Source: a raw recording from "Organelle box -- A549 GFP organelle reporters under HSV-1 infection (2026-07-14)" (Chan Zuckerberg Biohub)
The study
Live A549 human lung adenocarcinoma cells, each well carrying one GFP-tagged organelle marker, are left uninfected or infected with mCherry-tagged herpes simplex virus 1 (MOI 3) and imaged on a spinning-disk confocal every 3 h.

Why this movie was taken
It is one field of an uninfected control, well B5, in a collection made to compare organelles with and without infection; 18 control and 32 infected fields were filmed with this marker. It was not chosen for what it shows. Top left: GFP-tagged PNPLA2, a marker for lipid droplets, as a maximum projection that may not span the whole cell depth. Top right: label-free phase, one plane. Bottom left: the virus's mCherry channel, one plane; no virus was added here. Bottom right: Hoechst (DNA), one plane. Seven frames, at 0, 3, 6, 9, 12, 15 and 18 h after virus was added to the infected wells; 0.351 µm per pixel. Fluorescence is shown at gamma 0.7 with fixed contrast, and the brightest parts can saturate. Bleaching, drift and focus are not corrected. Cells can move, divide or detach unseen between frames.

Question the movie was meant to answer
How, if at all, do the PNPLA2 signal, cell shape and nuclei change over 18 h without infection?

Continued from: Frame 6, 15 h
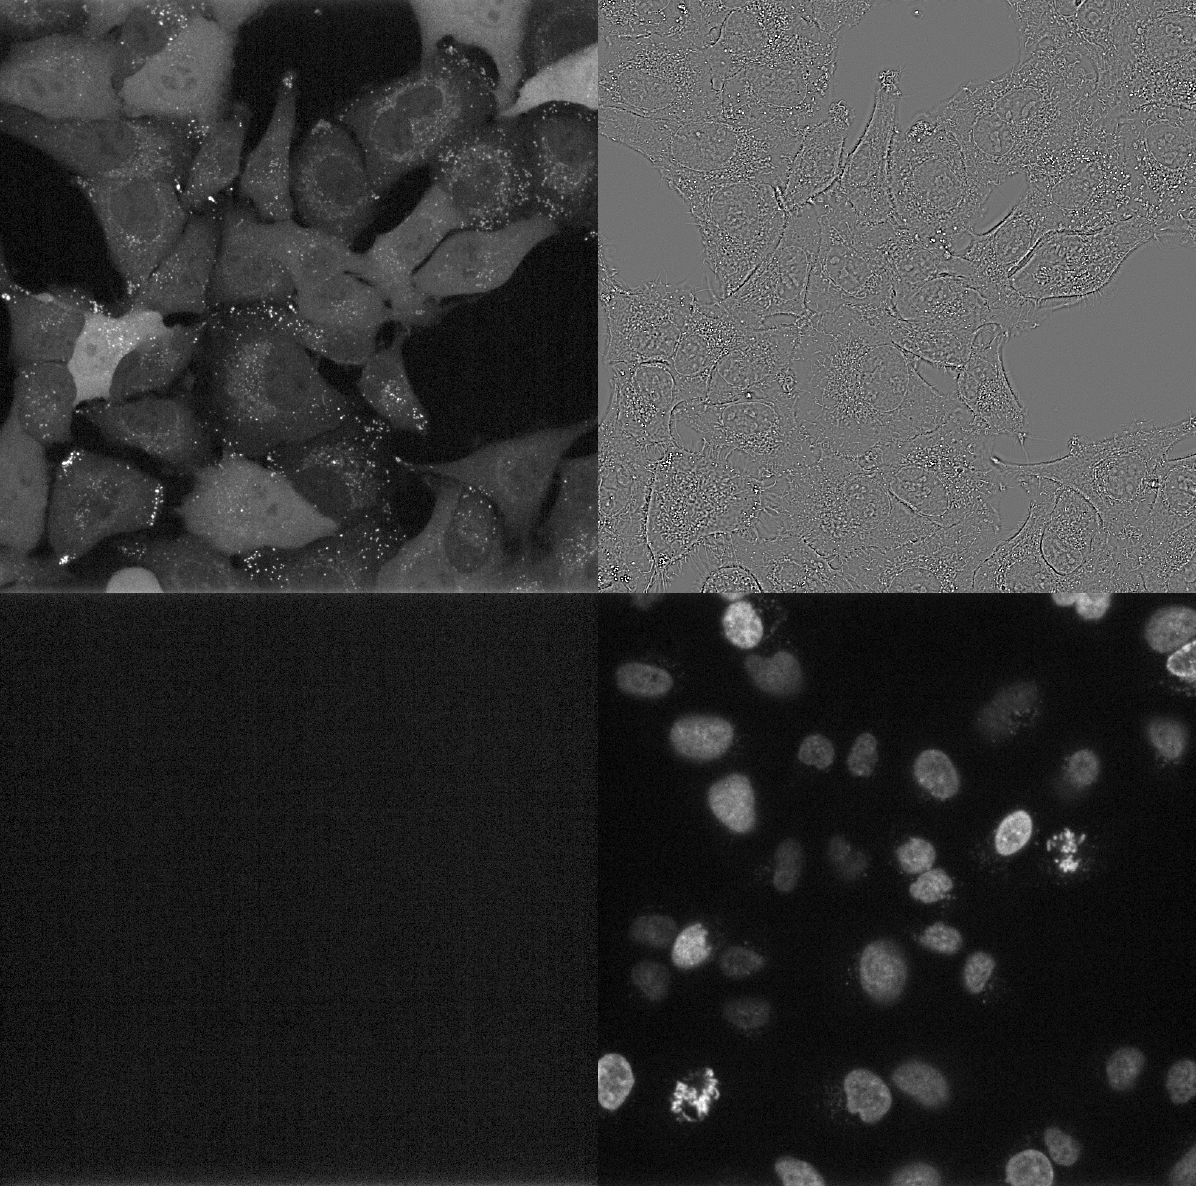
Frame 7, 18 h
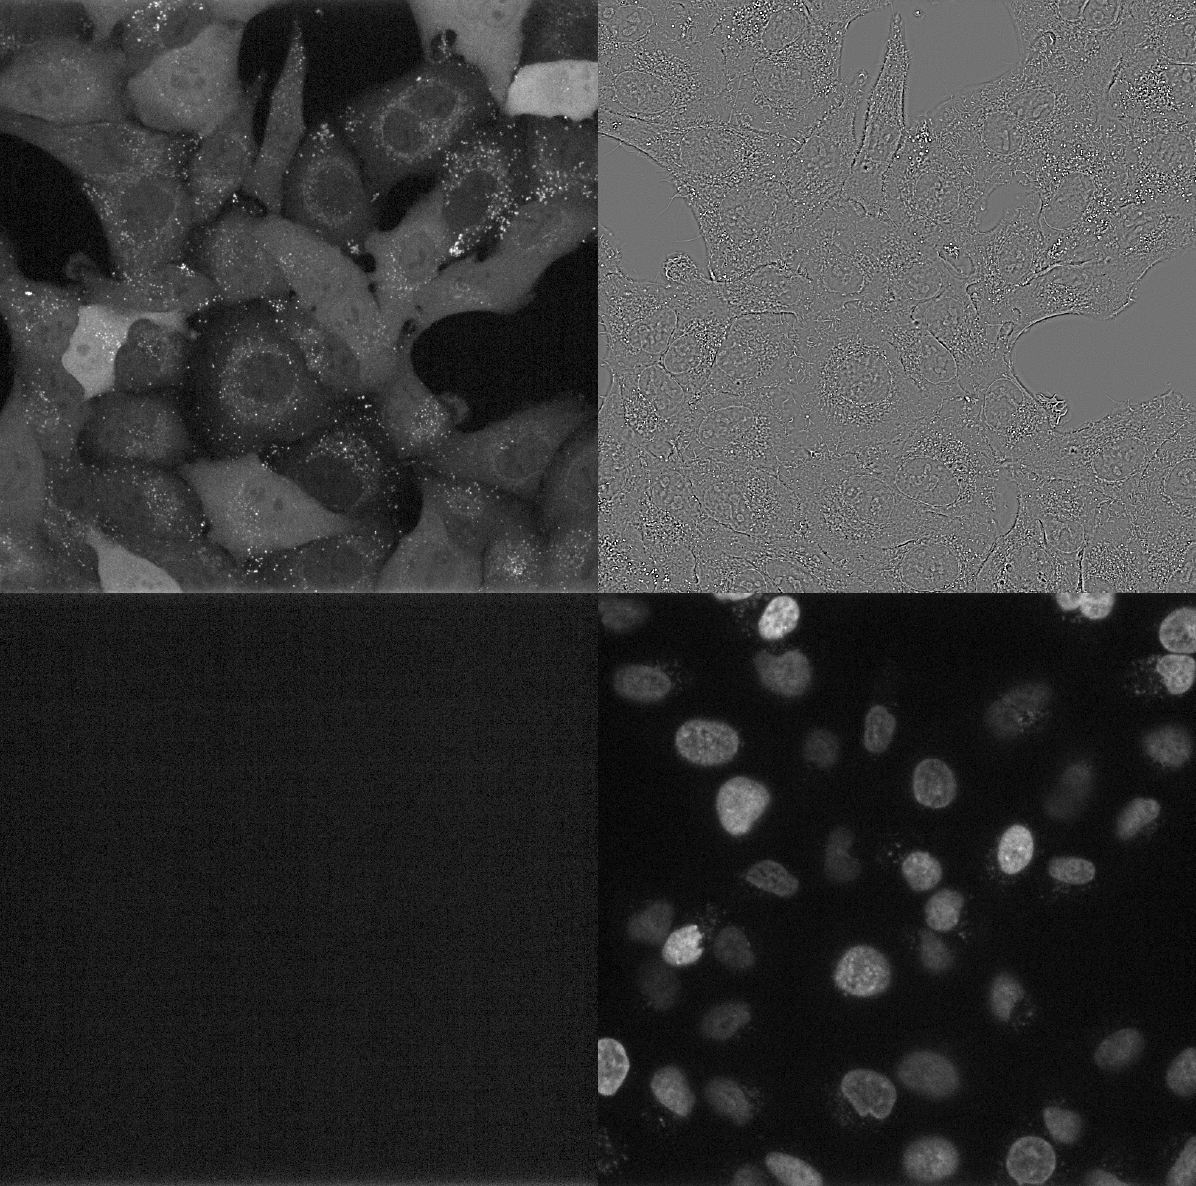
The burst of division is resolving as new daughters return to interphase and respread. The lower-left cell with condensed chromatin has been replaced by two smooth nuclei. The right-hand one probably also divided, leaving two nuclei along its long axis, though a neighbour's nucleus could have moved in. No condensed mitotic figures are visible now. The lower-left daughters have finer, scattered PNPLA2 puncta instead of marginal clumps, so those clumps were transient, probably following shape change rather than new lipid storage.

The daughter at the free edge has moved again: its nucleus has advanced about 12 µm, and its body has become blunt and covers the place where its pointed tip was held, so adhesion there did not permanently stop it. A small cluster of blebs sits against its front, perhaps remains of the tip or shed material. A spreading cell from below now meets this daughter, closing the lower side of the opening behind it. The large central cell, whose puncta lay mostly on one side of its nucleus, now rings a more centred nucleus with them; the cause is unclear.

Over 18 h, this uninfected field stays adherent, motile and proliferative, with no viral signal. PNPLA2 puncta persist and repeatedly rearrange, but they are dimmer than at 0 h, so infected cells must be compared with time-matched controls that already change considerably.

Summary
Uninfected A549 cells store triglyceride in lipid droplets, and tagged PNPLA2 (ATGL, the lipase that starts triglyceride breakdown) appears on puncta and in a diffuse pool. It reports where the enzyme is, not its activity. At 0 h most cells held many puncta, while a few glowed almost evenly. One cell of an isolated pair rounded up in mitosis at 3 h and had respread by 6 h, probably with two nuclei in one body. The islands touched at 6 h and joined broadly by 9 h, while a puncta-rich cell overtook the tailed cell and became the leader at the free edge; the sheet kept reshaping at 12 h. At 15 h six or seven nuclei, including those of both these cells, had been replaced by pairs, and two more cells had condensed chromosomes. By 18 h no mitotic figures remained and daughters were respreading. Visible nuclei rose from roughly 33 to 45, mostly through division, though some cells may have moved in. Puncta shifted between tips, margins and perinuclear zones throughout, probably following shape change, and many daughters kept them.

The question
Partly answered. Cell shape and nuclei change considerably without infection: islands merge (0, 6 and 9 h), cells divide (3, 15 and 18 h), cells cover about two thirds of the field at 18 h against half at 0 h, and most nuclei stay smooth and interphase. No viral mCherry signal is visible. PNPLA2 puncta move and persist, but fade: bright puncta fall from about 35 to 13 per 1000 µm² of cell, and the diffuse pool dims by about a quarter. Three other control fields, two of them from another well, fade alike (to about 12 or 13), so this is part of the baseline. Because both pools dim, bleaching or dilution by growth and division could explain much of it; focus and captured depth also vary, so it cannot be read as lipid loss. Samples 3 h apart miss divisions and cannot give typical rates.

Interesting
1. The cell that divided at 3 h seems to keep two nuclei in one PNPLA2-positive body (6 to 18 h), suggesting failed cytokinesis. Its nucleus was lobed beforehand, but a link is speculative. A cell in the upper right island already held two touching nuclei in one body at 0 h, so such cells may be part of this culture's baseline. Moderate confidence; a membrane dye and 5-minute imaging would reveal any furrow or hidden border.

2. Evenly bright cells have few obvious puncta. In one near the lower edge, puncta were present from early on and stood out more as its diffuse pool fell by about half. Excess tagged enzyme may saturate droplets or, if active, consume them, making the marker alter what it reports: overexpressed GFP-tagged PNPLA5, a relative, shrinks droplets in HeLa cells (PMC3669214), and ATGL overexpression depletes them in fly border cells (PMC13539429). Low to moderate confidence in the cause here; test with a neutral-lipid dye, an ATGL inhibitor and a catalytically dead tagged version.

3. The compact, irregular, Hoechst-bright nucleus lasts 18 h in an attached, shape-changing cell with strong diffuse PNPLA2, without visible division. Its outline covers about 80 to 130 µm², smaller than most interphase nuclei before the burst of division. Confident that it persists, unsure why: senescence, stress, altered chromatin or high dye uptake are possible. Test with a histone reporter, caspase and senescence markers, and DNA content measurement.

